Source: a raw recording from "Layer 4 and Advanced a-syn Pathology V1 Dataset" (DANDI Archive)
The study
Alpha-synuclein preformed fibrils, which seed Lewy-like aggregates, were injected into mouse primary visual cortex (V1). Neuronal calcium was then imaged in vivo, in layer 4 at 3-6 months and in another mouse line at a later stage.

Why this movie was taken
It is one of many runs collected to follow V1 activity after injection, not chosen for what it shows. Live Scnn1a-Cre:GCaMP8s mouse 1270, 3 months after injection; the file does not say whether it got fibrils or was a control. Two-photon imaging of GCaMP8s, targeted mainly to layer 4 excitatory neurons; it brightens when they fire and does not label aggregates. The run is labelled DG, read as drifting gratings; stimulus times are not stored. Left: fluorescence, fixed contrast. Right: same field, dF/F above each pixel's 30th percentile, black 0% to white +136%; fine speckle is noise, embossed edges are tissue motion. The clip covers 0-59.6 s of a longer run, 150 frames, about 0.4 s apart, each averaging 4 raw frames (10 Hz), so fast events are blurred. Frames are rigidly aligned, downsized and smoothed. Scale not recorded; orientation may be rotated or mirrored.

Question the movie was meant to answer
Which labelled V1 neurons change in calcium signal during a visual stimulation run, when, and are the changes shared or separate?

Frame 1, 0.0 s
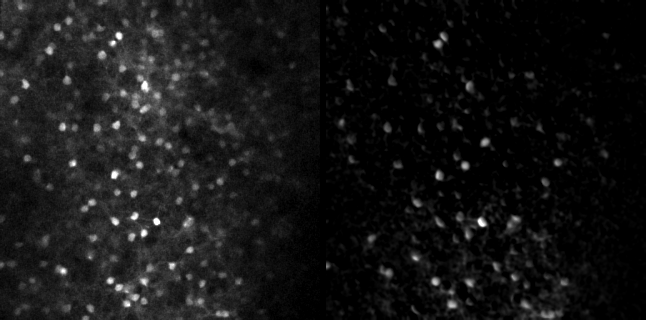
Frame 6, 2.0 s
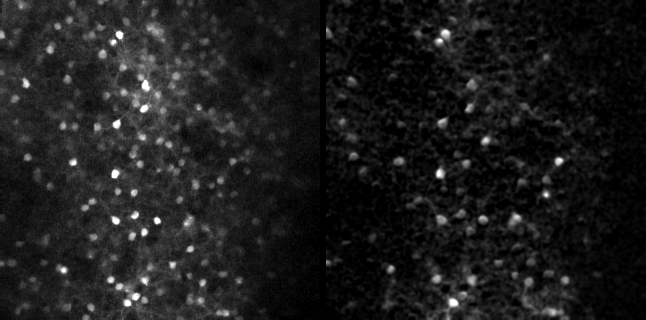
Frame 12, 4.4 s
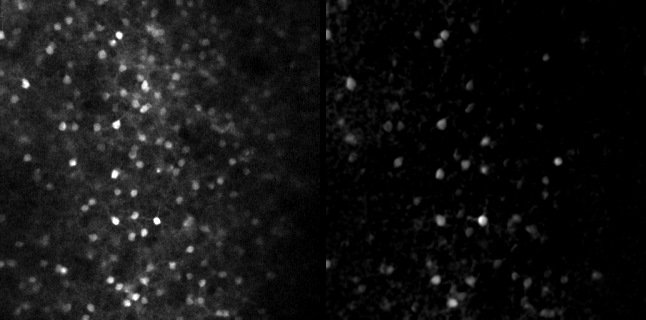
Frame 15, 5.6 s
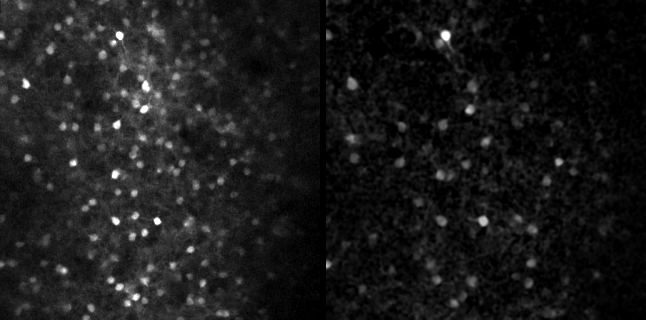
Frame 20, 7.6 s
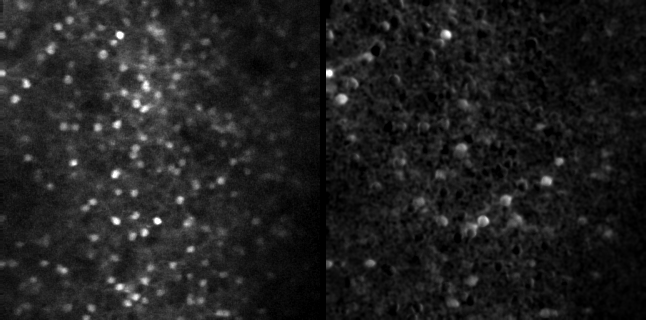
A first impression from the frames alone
Shared neurite signal may be gated on a skipped 4 s grid. Seen: the deepest lulls begin near 24.0, 32.0, 36.0 and 48.0 s, with further quiet backgrounds at about 4.4-4.8 and 52.0-52.4 s, all close to multiples of 4 s. Many glows instead fall near the middle of such cycles (about 2.4, 10.0, 22.8, 33.6, 38.0, 41.6, 53.6 and 57.6 s). Lulls recur at the same phase but not in every cycle. Exceptions are a dark background at 18.0-18.4 s and glows at 5.6 and 25.2 s. Inference: a trial clock may set when common input can start or stop, while arousal or grating identity decides whether a given cycle produces a strong wave. The phase pattern was noticed after the fact, and the field-wide 4 s component is only about p 0.09 after searching over periods.

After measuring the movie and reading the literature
Visual cortex dims on a four-second beat
In three of five visual stimulus recordings, each from a different mouse, the diffuse glow of the visual cortex clearly tends to drop on a four-second beat with some beats skipped, with weaker evidence in the other two and none found in the one spontaneous recording, so it probably follows the stimulus schedule, whose times were not stored.

The first reader suspected that quiet moments in the shared background of this layer 4 recording fall on a 4 s grid, with cycles skipped. The pattern was noticed afterwards, so the real test lies in movies that reader did not see.

In the main movie the lulls are plain. Background fluorescence falls by up to 16% within one 0.4 s frame, and the eight steepest falls, forming six lulls, sit within 0.4 s of a multiple of 4 s. In the four deepest, the whole field dims by about a fifth. Yet only 5 of 14 grid points show a change below -5%. Judged by a sine and a search over periods, this movie alone is not convincing (p 0.14-0.17).

The held-out movies support the period. Falls lock to 4 s with p<=0.01 in three of four other grating runs and p=0.05 in the last. Pooled, 4.0 s is the best period of 2-12 s (global p=0.0002). Not all are equally firm: removing movement leaves other2 at p=0.14, and shuffling intervals leaves other6 at 0.16. Main, other3 and other5, from three mice, pass every check. The single spontaneous run shows no lock (p=0.89), although shallow lulls could have been missed there.

The dimming is not a light leak, because it scales with local brightness, and the main movie has no 4 s movement. A laser or shutter rhythm would not be expected to skip cycles or vanish in the spontaneous run, but no power log exists. Other5 does move at 4 s, so stimulus-locked behaviour may contribute there.

The best reading, an inference at 0.8, is that gratings alternate or change on a 4 s cycle and shared V1 activity follows. Reliable neuropil responses to gratings, with broad state-dependent fluctuations, are known in layer 2/3 (PMC5519560). The 'neurite' label is too narrow: somata move with the background (r=0.97).

The 'gate' is less secure. Falls are better timed than rises in two of five movies, not in the main one. Why cycles are skipped is untested for grating identity, pupil and running; movement and preceding level do not explain it in the main movie. Against a simple account, single cells do not start on the grid in any movie, and the phase relative to run start differs between recordings.

So the observation is right and, with the other movies, stronger than the reader claimed. It recovers a probable trial clock, but the biology is mostly expected, and nothing bears on alpha-synuclein.

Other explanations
1) Intrinsic fluctuation or arousal with chance alignment: 0.06. It explains variable depth but not 4.0 s as the best pooled period of held-out runs. Arousal may still set depth: falls are deeper after high levels in other5 (-0.62, p=0.01) and other2 (-0.53, p=0.04), trend in other3 (-0.50, p=0.07), partly regression to the mean; no link in the main movie (-0.30, p=0.30; movement 0.13, p=0.67).
2) Stimulus-locked movement or focus change: 0.07. Shifts vary at 4 s in other5 (p=0.007 and 0.012) and by permutation in other3 (0.02; 0.13 with an autocorrelated null), and removing movement weakens other2 to p=0.14. Against it as the main cause: no such movement in the main movie, and the lock survives regression in main, other3 and other5 (p<=0.0007). Axial shifts, whisking and pupil are untested.
3) Laser, shutter or trial-wise acquisition on a 4 s clock: 0.05. The near-uniform fractional loss in the main movie fits it; skipped cycles, the localised loss in other3 and absence in the spontaneous run speak against it. No power log exists.
4) Monitor light leak: 0.01. It should add equally to dark and bright pixels in every cycle (19 say otherwise).
5) Display, averaging or clip processing: 0.01. Signal is in the fixed-contrast left panel, and the same processing gives no lock in the spontaneous run.

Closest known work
Nearest opened: PMC5519560 (passages). Neuropil in mouse V1 layer 2/3 responds strongly to gratings alternating with gray screen, more reliably than somata, with coherent stimulus-independent fluctuations that depend on brain state. SAME: a stimulus-driven shared background plus a coherent variable part. DIFFERS: layer 2/3, OGB/GCaMP6s, 0.5-0.6 s gratings with known times. LEFT AS NEW: only the layer 4 example with skipped field-wide lulls on a recovered 4 s clock; the passages read do not describe these, and the whole paper was not read. PMC7092962 (passages): layer 4 responds to gratings nearly twice as strongly as superficial layer 2/3; no lulls in the passages read. PMC8643497 (passages): alpha-synuclein seeding raises activity at rest and during whisking; no grating clock in the passages read. PMC6971207, layer 4 V1 with gratings: abstract only, not opened.

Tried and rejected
- Single-cell onsets: no 4 s lock in 6 of 6 movies (p 0.08-0.99). Single-cell falls are few and often movement bursts; p 0.04-0.05 in other5 and other6.
- Turnover of the active set of cells: 4 s p=0.056 (main), 0.059 (other3), others 0.17-0.55.
- Common phase on the run clock: main, other6 and other3 lie within 0.9 s, other2 and other5 do not.
- 2 s period: also significant for falls in held-out runs (Fisher p about 2e-6); expected of sharp locked falls, but 2 s steps remain possible. In the spontaneous run falls at 2.0 s give p=0.03, uncorrected.
- 10 s: other2's best sine (global p 0.037).
- Movement as the cause of skipping: no significant correlation.

